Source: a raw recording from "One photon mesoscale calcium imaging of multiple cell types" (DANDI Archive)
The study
The collection images the dorsal cortex of mice with GCaMP6 in one neuron class (excitatory, or PV, SOM or VIP inhibitory interneurons). Excitatory-line mice were imaged awake and anaesthetized, interneuron lines awake, so that cortex-wide activity can be compared across brain states and cell types.

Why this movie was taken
It is one of the awake VIP-interneuron recordings, not chosen for any event; no stimulus or behaviour is recorded. Both hemispheres are seen from above, front at the top (possibly mirrored). Left: raw fluorescence at 470 nm excitation, vessels dark. Right: 470 nm dF/F minus 395 nm (largely calcium-insensitive reference) dF/F, each relative to the pixel's median in this clip; brighter means more calcium, black -1.7%, white +13.8%, so no change is dark grey. GCaMP6 reports pooled activity; single cells are not resolved. Each wavelength was taken at 10 Hz; three raw frames are averaged per movie frame (about 0.3 s), 200 frames, 0 to 59.7 s. The right panel is smoothed, with dim and saturated pixels damped; no motion or bleaching correction. Vessel-shaped changes and flicker outside the brain are residual blood or movement signals. Scale not reliably recorded.

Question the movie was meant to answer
Does the pooled calcium signal of VIP interneurons change across the dorsal cortex of an awake mouse over about a minute, and if so where, when and how similarly in the two hemispheres?

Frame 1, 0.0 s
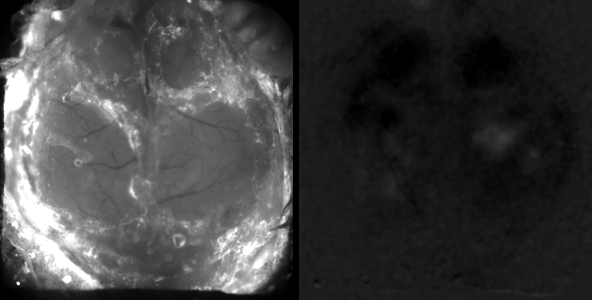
VIP interneurons, a sparse inhibitory class concentrated in the upper cortical layers, are the cells reporting here, through GCaMP6 that brightens when spiking and synaptic input raise their calcium. In other work they mainly inhibit SOM, and to a lesser extent PV, interneurons, so their firing can release pyramidal cells from inhibition. Acetylcholine, long-range cortical input and arousal or locomotion recruit them. The signal pools many somata and processes across both hemispheres, beneath pial vessels that stay dark because haemoglobin absorbs light. With no stimulus, the recording asks whether spontaneous changes in brain state move this population together or region by region.

At the start the VIP population is mostly near or below its typical level for this minute, with no cortex-wide activation. Frontal cortex, probably motor areas, is below its median in both hemispheres, a roughly mirrored dip that suggests shared low drive. One hemisphere also dips more laterally, farther back. The other holds a modest focus of raised calcium behind the frontal region, possibly in somatosensory or parietal cortex, with only a faint counterpart across the midline. That could be local VIP recruitment, but one frame cannot exclude imperfectly subtracted blood signal. Low here means below the clip median, not silence.

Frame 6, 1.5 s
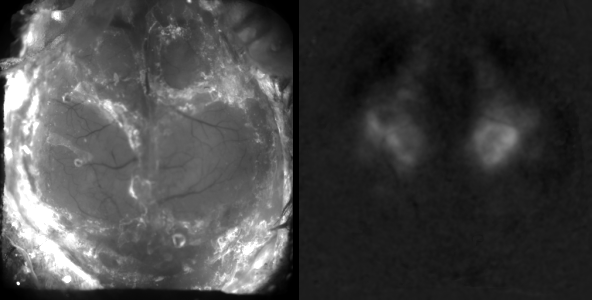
VIP interneurons in both hemispheres are now recruited together in mirrored patches behind the frontal region, probably limb and trunk somatosensory cortex. The build-up is uneven: the signal rises weakly by 0.6 s and eases at 0.9 s. By 1.2 s it strengthens along an oblique posterolateral edge on each side, then between 1.2 and 1.5 s it climbs steeply and fills the patches. The early focus was lopsided, but its counterpart has now caught up, though it remains weaker and more elongated.

This mirrored pattern makes blood contamination a less likely source of the earlier focus. It suggests a shared drive, such as callosal or thalamic input, or sensory feedback from a body movement, but no behaviour was recorded. The sharp edge may mark a boundary between cortical areas. Posterior cortex stays near its median and frontal cortex remains partly depressed, so this is regional recruitment rather than global arousal. Local disinhibition of pyramidal cells could follow, but this signal cannot show it.

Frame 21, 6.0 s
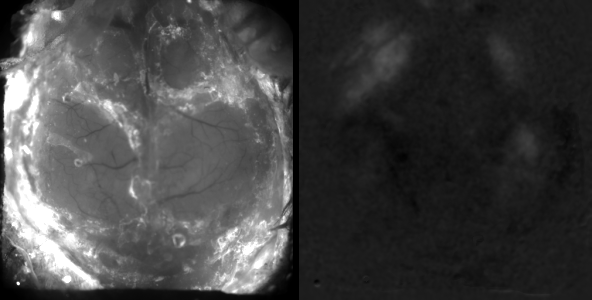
VIP recruitment passes from a shared somatosensory event to a posterior one, then to less symmetric lateral and frontal events. The paired patches peak at 1.8 s, fade by more than half by 2.4 s and nearly vanish by 3.0 s, so their common drive was brief; GCaMP decay and falling activity both shape this decline. As they fade, frontal VIP calcium dips again on both sides at 3.0 to 3.3 s, so the two regions do not simply rise together. Meanwhile broad patches farther back rise in both hemispheres, reaching about 1 to 2% above median at 3.9 to 4.2 s, probably in parietal or visual cortex. Activity may therefore pass to homologous posterior areas.

A focus then builds lateral to the earlier, stronger patch, peaks near 5.4 s and wanes by 6.0 s with no clear counterpart. This is probably one-sided input to lateral somatosensory cortex, perhaps from whisker or limb movement. Frontolateral cortex, possibly motor, rises weakly on both sides at 4.8 to 5.1 s, eases, then jumps at 6.0 s, more strongly in the opposite hemisphere. The mirrored placement favours shared neural drive; streaks in the stronger band follow bright tissue, but no tissue shift accompanies them.

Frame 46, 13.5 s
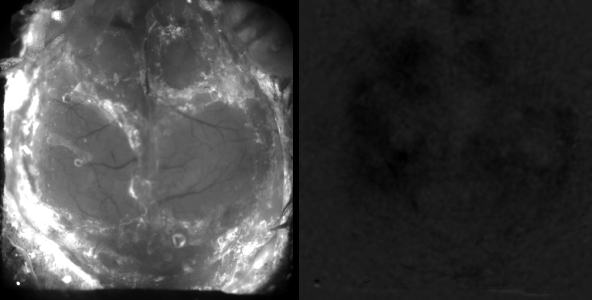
VIP recruitment shifts from frontolateral to more posterior cortex, then moves through paired arcs before collapsing. The frontolateral bands, probably motor or anterior somatosensory, are strong and long at 6.6 to 7.2 s. Strengthening on both sides without any tissue shift supports shared neural drive. By 8.4 s they have mostly faded, while VIP calcium rises in patches farther back in both hemispheres, probably somatosensory to parietal cortex. At 9.6 s this posterior activity is fading on one side but persists on the other, and frontal VIP calcium has dropped below median on both sides. This could reflect successive sensorimotor inputs or activity passing between areas; the sampling cannot show a travelling wave.

Smaller events follow, first matched and then lopsided. A narrow somatosensory focus appears at 11.1 s and peaks at 11.4 s, with a weaker, roughly mirrored arc opposite. It borders bright tissue, but the tissue is still, so local recruitment is more likely than movement. At 12.0 to 12.3 s the arc from medial to posterolateral cortex dominates in the opposite hemisphere, as if shared drive becomes one-sided. By 13.2 s both sides have subsided and frontal calcium is low again, and the hemisphere with the stronger frontal band is broadly below median, suggesting lower drive there, not necessarily silence.

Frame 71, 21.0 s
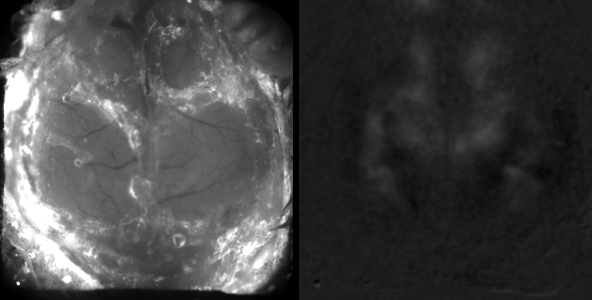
VIP interneurons leave their low state and go through a series of mostly mirrored recruitments, so shared bilateral drive returns. Calcium is back near median by 14.7 s and rises weakly and unevenly along the frontal bands from about 15 s. By 17.4 s both frontal areas, probably motor cortex, are strongly raised, at about 2% above median. A compact focus farther back, perhaps in trunk somatosensory or parietal cortex, is already weakly active in one hemisphere from about 16 s. As the frontal bands fade, it peaks at 18.6 s together with a stronger counterpart, while lateral cortex next to that counterpart is below median. Paired foci this discrete probably reflect matched inputs to homologous areas; vessel artefact would be less likely to mirror so closely.

Because the first focus overlaps the frontal rise, the frontal and posterior populations are partly co-active rather than following a fixed order. The stronger focus lasts until 19.8 s, when activity is patchier and less matched. By 20.7 to 21.0 s medial frontal strips, central arcs and posterolateral patches are raised together on both sides, so frontal and more posterior areas can be co-recruited, perhaps by movement or arousal. The most posterior cortex stays near median.

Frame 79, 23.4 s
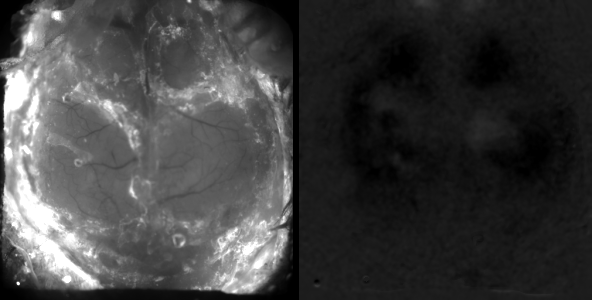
VIP recruitment contracts from many areas to one matched pair of patches, then gives way to a mirrored low state. Frontal VIP calcium fades by 21.3 s and is near or below median by 21.9 s, while the central arcs persist and condense into oblique patches, probably limb or trunk somatosensory cortex, clearest on both sides at 22.2 s. Frontal and somatosensory VIP populations can therefore uncouple within about a second, as if somatosensory drive outlasts frontal drive. One patch weakens first; its partner stays stronger at 22.5 s and is only faint by 23.4 s. The weaker patch overlaps bright tissue, but the tissue does not shift, so both patches are more likely neural.

Frontal VIP calcium keeps falling to a deep bilateral dip at 23.4 s, about 1.6% below median, with lateral cortex also low. Similar dips accompanied fading posterior activity at 3.0 to 3.6 s and 9.6 s. The 470 nm signal itself falls by about this much while the reference stays near its median, so incompletely subtracted blood inflow probably adds little. Drive may be withdrawn, or SOM cells may inhibit VIP cells.

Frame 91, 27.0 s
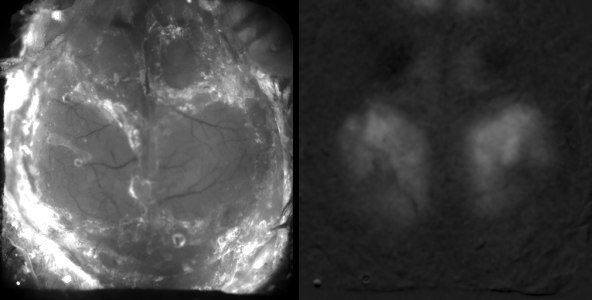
VIP interneurons stay in the low state for about three seconds, then a shared drive abruptly recruits both hemispheres. Frontal VIP calcium remains below median until 26.7 s. Against it, one hemisphere forms a small somatosensory focus with no clear counterpart, which peaks near 25.2 s and fades by 26.4 s, when a weak lateral focus appears in the other. These look like separate local inputs.

Between 26.4 and 27.0 s, large mirrored patches rise together, probably in limb and trunk somatosensory cortex, with weaker medial tails reaching toward parietal cortex. The event recalls 1.5 s, and so rapid a rise favours synchronous neural input over slower blood changes. Fixed edges outside the brain also reverse contrast at 27.0 s, hinting at slight movement. The mouse may have moved, sending sensory feedback to both sides; displacement alone would hardly make broad matched patches. At the same moment medial frontal strips lift just above median on both sides, while the frontal core only becomes less low. Frontal VIP cells are therefore not excluded from the event, but their recruitment is far weaker than the 3 to 5% somatosensory rise.

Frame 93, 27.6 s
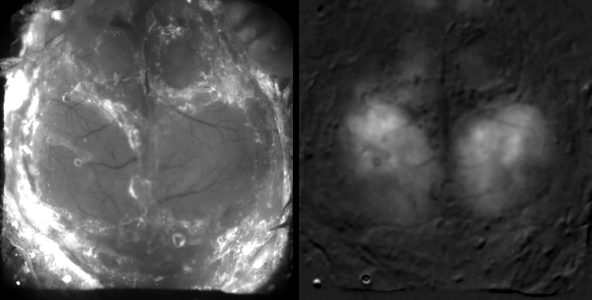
VIP recruitment in the paired somatosensory patches is still spreading, probably as part of a body movement. Calcium climbs most steeply by 27.3 s; by 27.6 s the medial parts pause while the anterolateral and lateral parts keep rising, and both patches widen. Drive is uneven within them: one hemisphere peaks anterolaterally, the other at two neighbouring foci, perhaps different limb or trunk representations.

Frontal VIP cells also leave their low state. Medial frontal strips reach about 1 to 1.5% above median on both sides, and the frontal core is above median more in one hemisphere than the other, so frontal recruitment is real but weak beside the somatosensory event. Posterior cortex rises too, to about 2% and 2.7% in the two hemispheres, so the recruitment is already spreading well beyond somatosensory cortex.

Relief-like edges now appear along vessels and outside the brain, strengthening the earlier hint that the tissue shifted. The patches were already bright before this peaked, which fits activity around movement onset, possibly motor-related or arousal input joined by sensory feedback. Displacement can explain the fine edges but not the smooth, matched patches.

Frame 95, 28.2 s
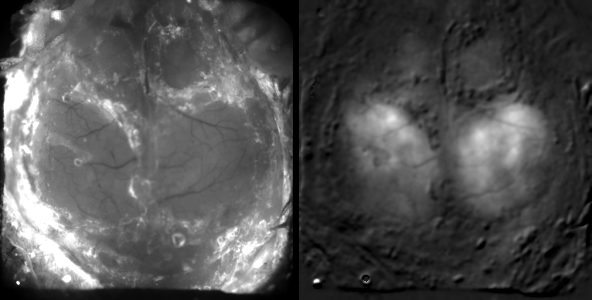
VIP recruitment is now sustained rather than a brief burst, and both hemispheres keep gaining calcium. The one with several foci climbs to 28.2 s both at its anterolateral lobe and medially, so its separate foci merge into one broad active region at about 10% above median. Its partner rises nearly as much anteriorly and medially, to about 9%, and only its lateral part eases, so its brightest spot now lies more medially. Drive is probably still increasing on both sides while shifting between neighbouring body representations.

The relief-like edges almost vanish at 27.9 s and return strongly at 28.2 s, while both patches persist and are already larger in the still frame. This strongly separates the calcium signal from displacement and suggests repeated movement. Continued feedback or arousal could sustain the drive, though residual blood signal may add to the weak midline rise.

Frontal calcium also climbs, to about 2% above median on both sides, and posteromedial cortex, perhaps parietal or visual, is recruited on both sides. The event is therefore becoming widespread, but remains centred on somatosensory cortex.

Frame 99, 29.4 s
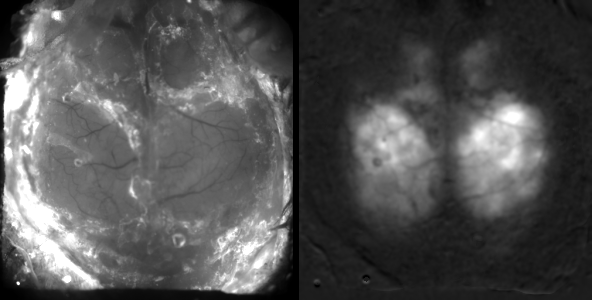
VIP interneurons are now in the strongest and most widespread recruitment so far, and it persists although displacement edges largely vanish at 28.5 s and return only weakly at 29.1 s. In the hemisphere with several foci, anterolateral calcium climbs until about 29.1 s and then nearly plateaus, while the medial hotspot is still gaining; anterolateral, medial and lateral hotspots hold their places. Fixed hotspots suggest several body representations driven together rather than a travelling wave. New rises more than two seconds after onset require continuing input, not just slow GCaMP decay. The 395 nm reference has by now fallen about 3 to 4% there, so part of the displayed height comes from its subtraction, which may overcorrect for blood inflow.

In the partner the anterior spot softens from its 28.5 s peak while its lateral and posterior parts fill in, so drive there is being redistributed. Medial frontal VIP cells, probably motor, are at about 3% on both sides by 28.5 s and stay moderately active. This broader co-recruitment fits sustained movement or arousal, perhaps with cholinergic input, yet the far posterior and outer lateral margins stay near median.

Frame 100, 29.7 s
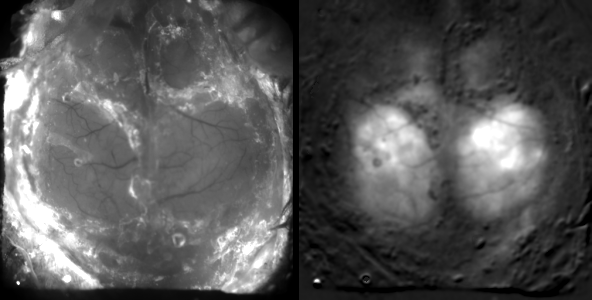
VIP drive is being redistributed within the strongest active region, apparently during another movement. In the hemisphere with several foci, the medial somatosensory hotspot jumps to the top of the display range and spreads laterally, by about 3% in the 470 nm signal alone. The lateral hotspot also brightens, while the anterolateral one dims. The foci keep their places but change in relative strength, so their populations probably receive partly separate inputs, perhaps from different limb or trunk representations.

The partner hemisphere gains too, by about 1.5% medially and laterally, so this added drive is lopsided on top of shared recruitment rather than confined to one side. Frontal, posterior and midline signals each step up by up to about 1%.

Relief-like edges return strongly along vessels and outside the brain, indicating renewed displacement. Because even the midline over the sinus steps up by a similar amount, displacement probably contributes to the small frontal and partner changes. It hardly explains the larger, broad medial gain, which fits fresh sensory feedback or motor-related input.

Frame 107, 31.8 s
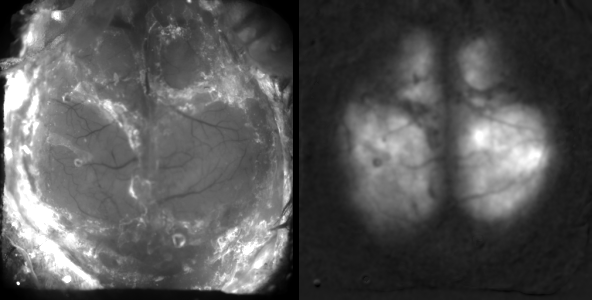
VIP recruitment passes its somatosensory peak and now includes frontal cortex strongly on both sides. In the hemisphere with several foci, the medial and lateral hotspots expand and merge through 30.0 to 30.3 s, the true peak in the 470 nm signal, then the merged peak shrinks to a small medial spot by 31.8 s while calcium brightens at the far lateral edge. Focal drive, perhaps from one limb or trunk representation, is probably waning as a neighbouring one gains input. The partner's hotspots also soften, but its cortex stays active out to the lateral margin. The imbalance persists: medial and lateral calcium are still about one and a half times higher in the hemisphere with several foci.

Medial frontal VIP cells, probably motor, stay flat to 30.9 s, then step up abruptly at 31.2 s and peak near 31.5 to 31.8 s at about 6% on both sides, as the somatosensory peak falls. The two populations uncouple in the opposite direction from 22 s. Displacement edges return at 30.9 s, just before this step, so another movement may have triggered it; the rise itself persists once the tissue is nearly still, so displacement cannot easily explain it. Motor-related input or arousal, perhaps cholinergic, could. The far posterior cortex remains near median.

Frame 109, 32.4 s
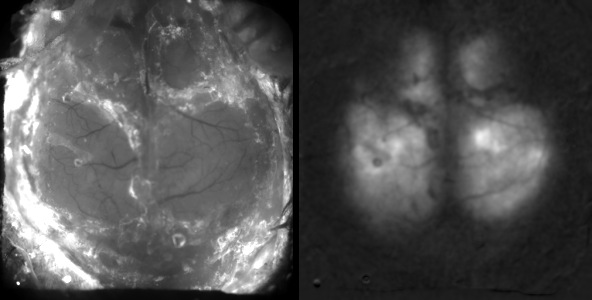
VIP recruitment is ebbing across both hemispheres but leaving focal somatosensory drive behind, so the broad and focal components separate. In the hemisphere with several foci, the lateral-edge hotspot that had just gained input dims quickly by 32.1 s, along with the surrounding cortex. The medial hotspot, probably a limb or trunk representation, stays bright and regains a short posterolateral extension by 32.4 s. Its partner dims at 32.1 s, then a central cluster brightens by 32.4 s, roughly opposite that extension, while its posterior cortex stays lower. This opposing change favours renewed, partly shared local input over slow GCaMP decay alone.

Medial frontal VIP cells, probably motor, fade on both sides, so the rise that began at 31.2 s was transient. Waning arousal or motor-related drive could withdraw the broad component while sensory feedback sustains the foci. Displacement edges are only faint, though the partner's cluster borders a bright ring of tissue, where small movements could exaggerate its gain.

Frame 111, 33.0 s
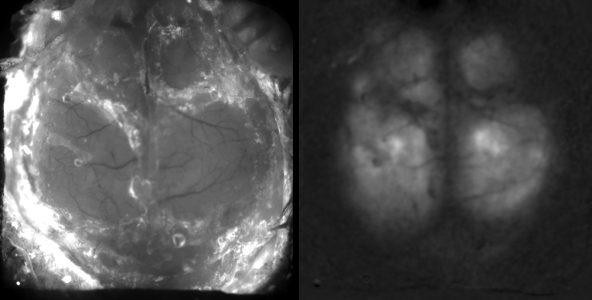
VIP recruitment keeps ebbing in somatosensory cortex, but the decline now exposes a closely mirrored pair of foci, as broad drive falls away faster than focal drive. In both hemispheres the surrounding cortex, including the lateral margins, dims through 32.7 s and further by 33.0 s. The medial hotspot and its partner's central cluster also weaken, yet still stand out, and the hotspot keeps its posterolateral extension as its peak softens. Matching positions suggest that homologous limb or trunk representations retain some shared input, although slow GCaMP decay from the strongest sites would also leave such remnants.

Frontal VIP activity redistributes rather than simply fading. The bright medial strips dim, while weaker calcium spreads laterally on both sides by 33.0 s, perhaps as motor-related drive reaches neighbouring territory. The partner hemisphere also gains a small anterolateral focus beside bright tissue, where faint streaks appear; the tissue is nearly still by now, so movement is a weak explanation. The two-sided frontal spread is smoother and more likely neural.

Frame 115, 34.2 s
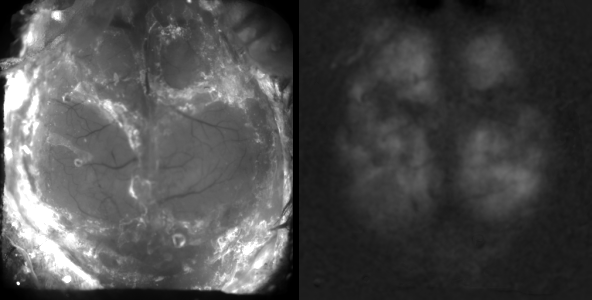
VIP interneurons lose most of their shared somatosensory drive, ending the long, strong recruitment that began near 27 s. The fall is not monotonic: calcium rebounds briefly on both sides at 33.3 s, in frontal cortex, the paired foci and the surrounding cortex, so one more shared input probably arrived. It then drops steeply through 33.9 s, and by 34.2 s the foci are faint. So quick a loss suggests abrupt withdrawal of drive, with GCaMP decay smoothing it; blood changes are usually slower. The focal drive I described at 33.0 s as outlasting the broad component therefore lasted only about another second.

The decline is uneven. In the hemisphere with several foci, a posterolateral band now outshines the fading medial hotspot, without an equally strong counterpart, suggesting residual one-sided input, perhaps to posterior somatosensory or parietal cortex. Frontal VIP calcium fades less and stays modestly raised on both sides, so here it outlasts somatosensory activity, opposite to 22 s. Motor-related or arousal drive could linger there as sensory feedback ends.

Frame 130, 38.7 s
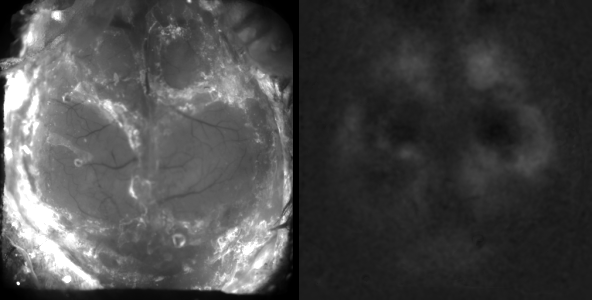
VIP interneurons pass from lingering posterior activity into a surround-like pattern, as recruitment persists around a mirrored pair of low zones in somatosensory cortex. The posterolateral band in the hemisphere with several foci stays bright through 35.7 s, then weakens by 36.6 s as the low zones become clear on both sides.

A second input then arrives. Frontal calcium, probably motor, climbs by 37.2 s, more strongly in that hemisphere. By 37.8 s both frontal areas are raised, along with medial foci and lateral margins that curve around the low zones. Most of this fades by 38.7 s, while the low zones deepen, particularly in the hemisphere with several foci.

So shared drive reached neighbouring territories but largely spared these zones. They could be losing input, or SOM cells could be inhibiting VIP cells there. Delayed blood inflow after the long recruitment may also deepen the dips, but would less easily explain the brief surrounding rise. The frontal rebound strengthens the case for separate frontal drive.

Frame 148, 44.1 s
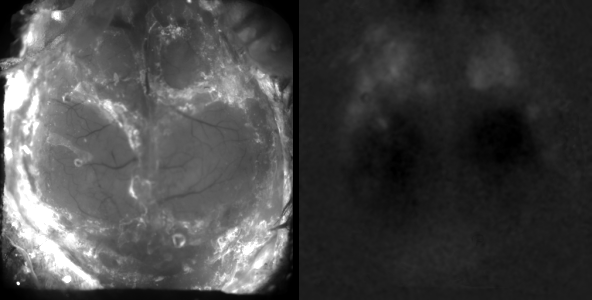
VIP interneurons settle into a split state, with frontal cortex modestly recruited while paired somatosensory zones lose drive. The surround-like pattern breaks up first: at 39.6 s the hemisphere with several foci keeps a strong posterolateral patch beside its low zone, without an equal counterpart, and this is fading by 40.5 s. A weak rise at 41.4 s makes the low zones shallower. They deepen again by 42.3 s, and by 44.1 s are the broadest and darkest yet, with the partner's extending farther back.

Frontal calcium, probably motor, rises on both sides by 43.2 s. It is strongest in the partner's frontolateral band; streaks there follow bright tissue, but no tissue shift accompanies them, and the smoother counterpart supports shared neural drive.

The low zones fluctuate and deepen about ten seconds after the long recruitment ended, which makes delayed blood inflow from that event, which I raised at 38.7 s, less likely as their main cause. The 470 nm signal itself is low while the reference has returned close to its median. Reduced sensory drive or SOM inhibition of VIP cells could contribute, though smaller blood changes remain possible.

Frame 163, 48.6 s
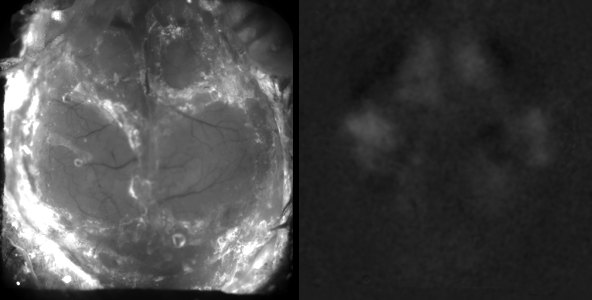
VIP interneurons leave the split state in steps, and a shared input then recruits a new pairing of lateral somatosensory and medial frontal cortex. Frontal calcium holds to 45.0 s, then fades by 45.6 s, while weak patches that began behind both low zones at 44.7 s persist. The partner's frontolateral band lasts longest, to about 46 s. By 46.8 to 48.0 s frontolateral cortex has itself dropped below median on both sides, so frontal drive was withdrawn before the somatosensory low zones had recovered.

The partner's lateral patch starts first, at 47.4 to 47.7 s, eases at 48.0 s and then strengthens. By 48.6 s a weaker counterpart has appeared opposite, and medial frontal strips, first visible at 48.3 s, have risen on both sides, flanked by still-low frontolateral cortex. These may be whisker or face somatosensory areas and motor areas, which are reciprocally connected in other work; whisking is a guess. The low zones largely fill within 0.6 s, leaving a remnant opposite the partner. Such rapid recovery favours changing neural drive over slow blood signals as their main cause.

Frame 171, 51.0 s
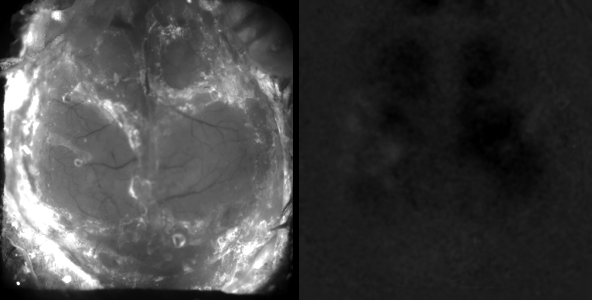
VIP interneurons lose the shared lateral somatosensory and medial frontal input within about a second, then fall into a low state that now includes frontal cortex. The paired lateral patches strengthen to 48.9 s, then fade sharply by 49.5 s as weak activity lingers farther back on both sides. By 49.8 s most recruitment is gone, so this was a brief volley, and the refilling of the low zones I described at 48.6 s was only temporary.

From 50.1 to 51.0 s, frontal VIP calcium sinks below median on both sides. The somatosensory low zone returns broad and deep in the hemisphere with several foci. Its partner has only a smaller dip, beside a weak focus that peaks near 50.7 s, probably residual one-sided input. GCaMP decay alone would not carry calcium below its typical level, so drive probably fell, perhaps with SOM inhibition. Delayed blood inflow may contribute, but the deepest zone lies medial to the patch that was most active on that side.

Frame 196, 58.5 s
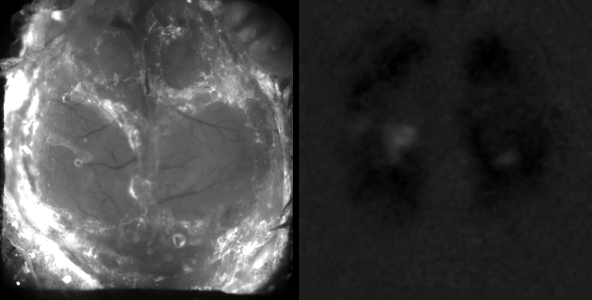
VIP interneurons stay in a low state broken by small, focal recruitments rather than another broad event. The partner's central focus, probably a limb or trunk representation, is weakly active at 51.9 to 53.4 s. A counterpart inside the opposite low zone is at least as strong at 52.2 to 53.1 s, then fades first, so this input is shared rather than one-sided. Both are gone by 54.3 s. The partner's focus then returns alone as a compact, brighter spot at 57.0 to 57.3 s, about 5% above median at its centre. Its recurrence suggests repeated local input, so the weak focus I called residual at 51.0 s was probably part of this series.

Between these episodes, both somatosensory low zones deepen into a broad, mirrored pair, deepest and widest at 54.3 to 55.5 s, so shared drive probably fell in both hemispheres. From 57.6 s a weaker counterpart reappears, peaks near 57.9 s and is faint by 58.5 s, when the partner's focus is dimmer, broader and more anteromedial, perhaps as neighbouring representations are engaged.

The partner's frontolateral band rises alone and briefly at 53.4 s, again with streaks but no tissue shift. By 58.5 s frontal calcium is deeply low on both sides, so focal somatosensory recruitment continues without frontal drive.

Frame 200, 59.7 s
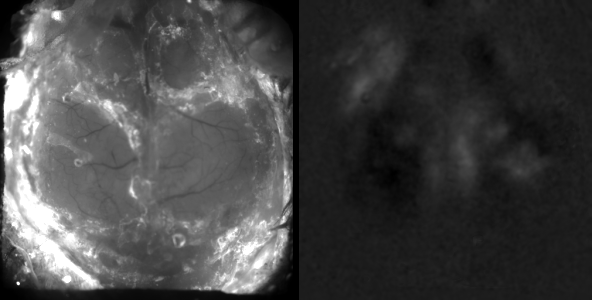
VIP interneurons leave the mirrored low state as drive returns to different territories in each hemisphere. The partner's central focus fades from 58.8 s, ending that local episode, while its frontolateral band begins rising posteriorly and extends forward by 59.7 s. Streaks there follow bright tissue, but the tissue does not shift, so neural recruitment is the simpler reading. Opposite, the frontal dip shrinks but remains.

From 59.1 s, calcium also rises in strips flanking the midline, perhaps retrosplenial or medial parietal cortex, and becomes stronger in the hemisphere with several foci. Paired placement suggests shared input, though residual signal from the midline venous sinus could contribute. That hemisphere's somatosensory low zone then partly fills with medial and lateral patches by 59.7 s, while the partner's stays low. So rapid and one-sided a recovery favours local neural drive over slow blood changes.

Across the minute, VIP activity therefore varies regionally, often mirrored but with shifting balance. The clip ends mid-rise, so whether the hemispheres converge again is unknown.

